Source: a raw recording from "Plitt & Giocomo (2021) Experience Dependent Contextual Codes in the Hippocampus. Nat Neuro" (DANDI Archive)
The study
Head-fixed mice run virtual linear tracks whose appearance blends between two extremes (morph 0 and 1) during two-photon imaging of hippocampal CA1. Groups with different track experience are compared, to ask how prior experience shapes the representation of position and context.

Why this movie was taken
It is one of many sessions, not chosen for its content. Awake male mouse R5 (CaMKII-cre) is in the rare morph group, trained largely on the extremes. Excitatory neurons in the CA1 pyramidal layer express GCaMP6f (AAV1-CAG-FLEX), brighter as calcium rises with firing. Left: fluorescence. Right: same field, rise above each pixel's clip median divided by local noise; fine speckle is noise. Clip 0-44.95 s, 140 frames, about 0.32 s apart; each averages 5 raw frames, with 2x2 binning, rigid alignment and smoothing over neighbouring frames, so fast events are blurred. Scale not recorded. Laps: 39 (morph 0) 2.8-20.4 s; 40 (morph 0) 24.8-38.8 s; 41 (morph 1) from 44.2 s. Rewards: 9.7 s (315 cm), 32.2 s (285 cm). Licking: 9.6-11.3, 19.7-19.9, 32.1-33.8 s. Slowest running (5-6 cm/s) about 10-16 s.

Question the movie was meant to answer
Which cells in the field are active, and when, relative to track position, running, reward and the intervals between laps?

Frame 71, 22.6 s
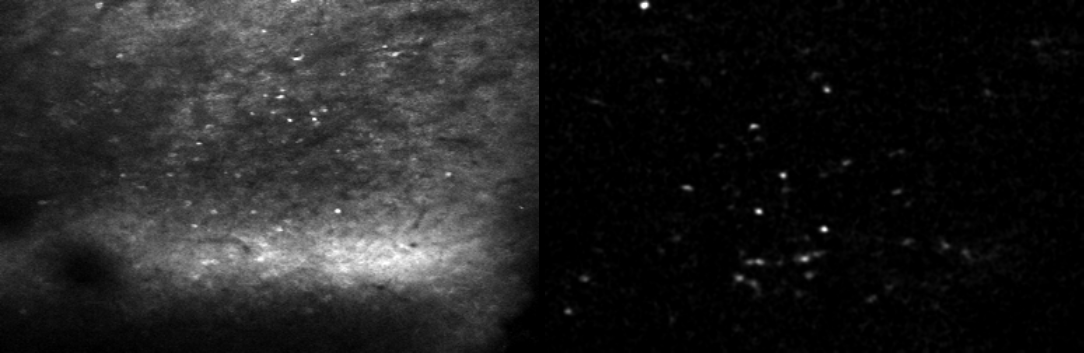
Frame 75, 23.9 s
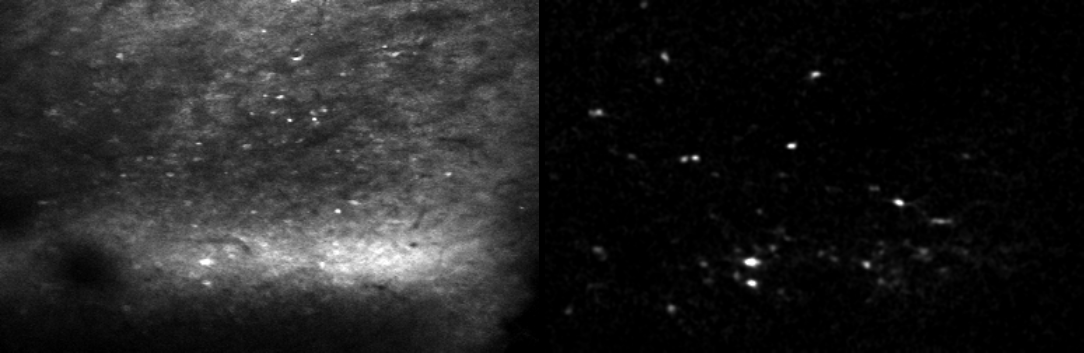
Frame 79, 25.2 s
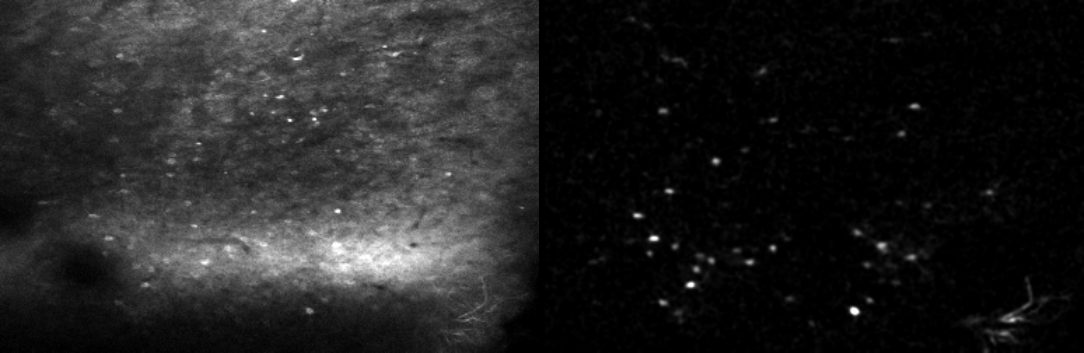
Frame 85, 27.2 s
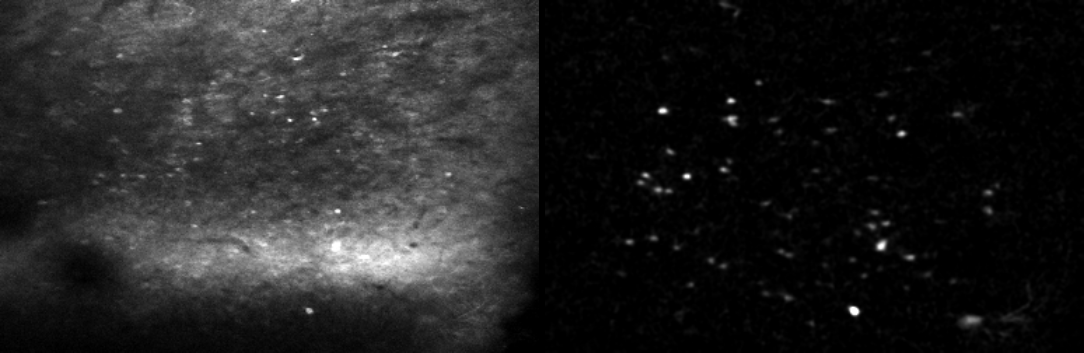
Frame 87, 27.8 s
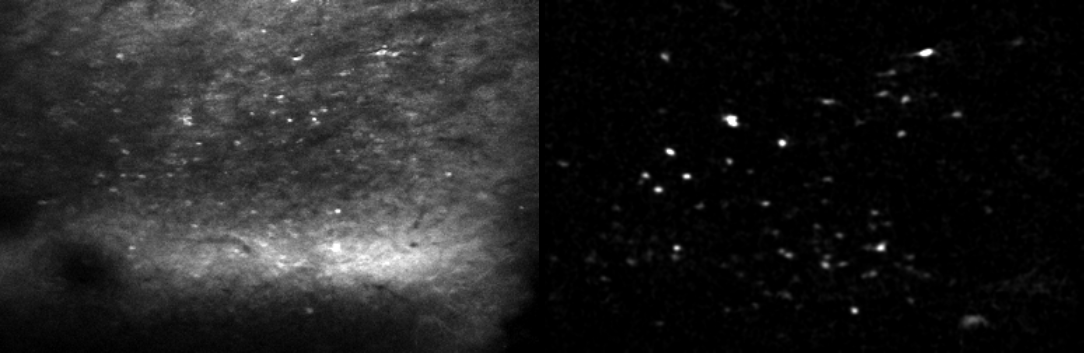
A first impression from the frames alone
Two cells fire in the same order, about 2 s apart, in both between-lap intervals. Frames show: A is strong around the end of lap 39 (20.4-22.0 s) and B follows at 22.6-23.0 s. After lap 40, A is active around 39.1-39.8 s and B at 41.1-41.7 s. B sits at the same place in both intervals, judged by eye against its neighbours. The notes recorded A's recurrence but not B's, and said the intervals do not simply repeat. Established: CA1 can produce sequences tied to elapsed time or to virtual position outside the main track. Inference: part of the interval activity may be a reproducible sequence locked to track end or to distance run in the interval. Two intervals and one pair could match by chance. Neither cell is clearly seen in this order in the 0-2.8 s interval, which is cut short by the clip start.

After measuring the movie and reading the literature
Two cells fire in order after both laps
In a mouse running virtual tracks, two hippocampal cells fired in the same order about 2.5 seconds apart after both laps in the clip, and a handful of other cells also kept roughly their timing, but neither cell is reserved for these pauses and two pauses are too few to say what sets the timing.

What counts against the finding comes first. The decisive test, all intervals of the session, cannot be run: the clip holds two intervals with a visible lap end. A and B also fire together in lap 39 with B slightly first, so A-then-B holds in 2 of 3 joint episodes. Among nine cells with clean peaks near both lap ends, 8 of 36 pairs keep their lag as well.

The observation itself is real. In 2 of 2 intervals A rises 0.2 s before lap end and B 2.1 and 2.4 s after it. Both are in raw fluorescence, footprints match at 0.98 and 0.97, and the image does not move. Averaging and smoothing blur onsets by a fraction of a second but cannot make a 2.3 s lag.

Is there a sequence beyond this pair? Modestly. With every cell active at either lap end removed, and starting 0.6 s later, the intervals still correlate at 0.130 (p 0.010 against window pairs, below 0.001 against per-cell shifts). Without A and B it is 0.105 (p 0.018 and 0.004). But this rests on five and four cells. Order alone is not convincing: 7.7% of arbitrary window pairs do as well, post-end order agrees in 11 of 15 pairs, close timing without A and B ranges from p 0.03 to 0.50, and whole-interval rho is 0.35.

In other movies the strict test passes in R3 (2 of 3 interval pairs) and once in R2 (1 of 3), and fails in R5's other session and in F5. Looser similarity there is therefore partly activity carried over from the track end.

Seen: repeated timing of a few cells. Untested: its cause. B keeps time rather than distance (56 vs 132 cm), three other cells keep distance, and population alignment slightly favours distance (0.208 vs 0.154). Running onset and the interval display remain possible.

The source paper could not be opened. The nearest paper opened, from the same laboratory, reports reward-relative sequences extending sparsely into a gray between-lap period and track cells dense at track ends. Time cells limited to a delay's first seconds and structured activity in a dark teleport are known. What is left is a small lap-end-anchored example: a new case of a known kind.

The less ordinary lead is R3: intervals after two morph 1 laps match at 0.752, pairs mixing morphs at about 0.18. One mouse, three intervals, with reward and duration confounded.

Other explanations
1. Coincidence of a pair picked by eye, about 35%. For: two intervals, opposite order in lap 39, 8 of 36 pairs equally matched. Against: population test without A and B, though on 4 cells.
2. Spill-over of end-of-track activity and slow decay, about 85% for A, which starts before lap end, and for much of the other movies' similarity, which falls when those cells are removed (R2 first pair 0.205 to 0.031). Not B (+2.1, +2.4 s).
3. Distance or running-onset code, about 40% for some cells; B argues against pure distance. Speed is known only as 2 s means.
4. Visual event in the interval display, about 25%. In the same laboratory's later task the interval is a static gray period of 1-5 s (5-10 s after a missed reward), then a 50 cm moving gray tunnel. Whether this experiment used it could not be read. B falls 1.9 and 2.7 s before next lap start, so it is not tightly locked to it.
5. Motion, neighbour mix-up or display artefact, under 3%.

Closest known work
Nearest: PMC12229899 (opened; Sosa, Plitt & Giocomo 2025, same laboratory). Same: CA1, 450 cm VR track, gray teleport period; reward-relative sequences extend sparsely into it and track-relative cells are densest at track ends. Differs: many laps, reward-anchored. Left as new here: only a small set of cells with lap-end-anchored timing across two single intervals.
PMC11964937 (opened; Sun et al. 2025): activity in a 2 s dark teleport closes the population trajectory into a ring; differs in fixed duration.
PMC12343883 (opened): rat CA1 time cells limited to the first few seconds of a delay, with or without running; differs in species and task.
PMC12712063 (opened): CA1 time or distance coding from run onset in VR, and internally generated sequences; differs in that integration is the task.
PMC12588557 (opened): CA1 sequences for implicit timing in an odour task.
PMC10706252 (opened): nothing on intervals in passages read.

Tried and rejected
Neighbour mix-up for B in the two intervals and motion: rejected. Interval-only cells: rejected. Pure distance for B: disfavoured within 2 s speed resolution. My earlier claim that three of four other movies repeat it: withdrawn after removing lap-end cells and adding a per-cell shift null. The a check result for the second R5 session and most R2 pairs did not survive that. Matching A and B to the second R5 session: alignment only moderate (r 0.54), different bright cells, not pursued. Positive control: position-matched laps 39 and 40 give 0.14 against -0.01 off-position. Not run: all intervals of the session (not supplied); F1 (only one complete interval).

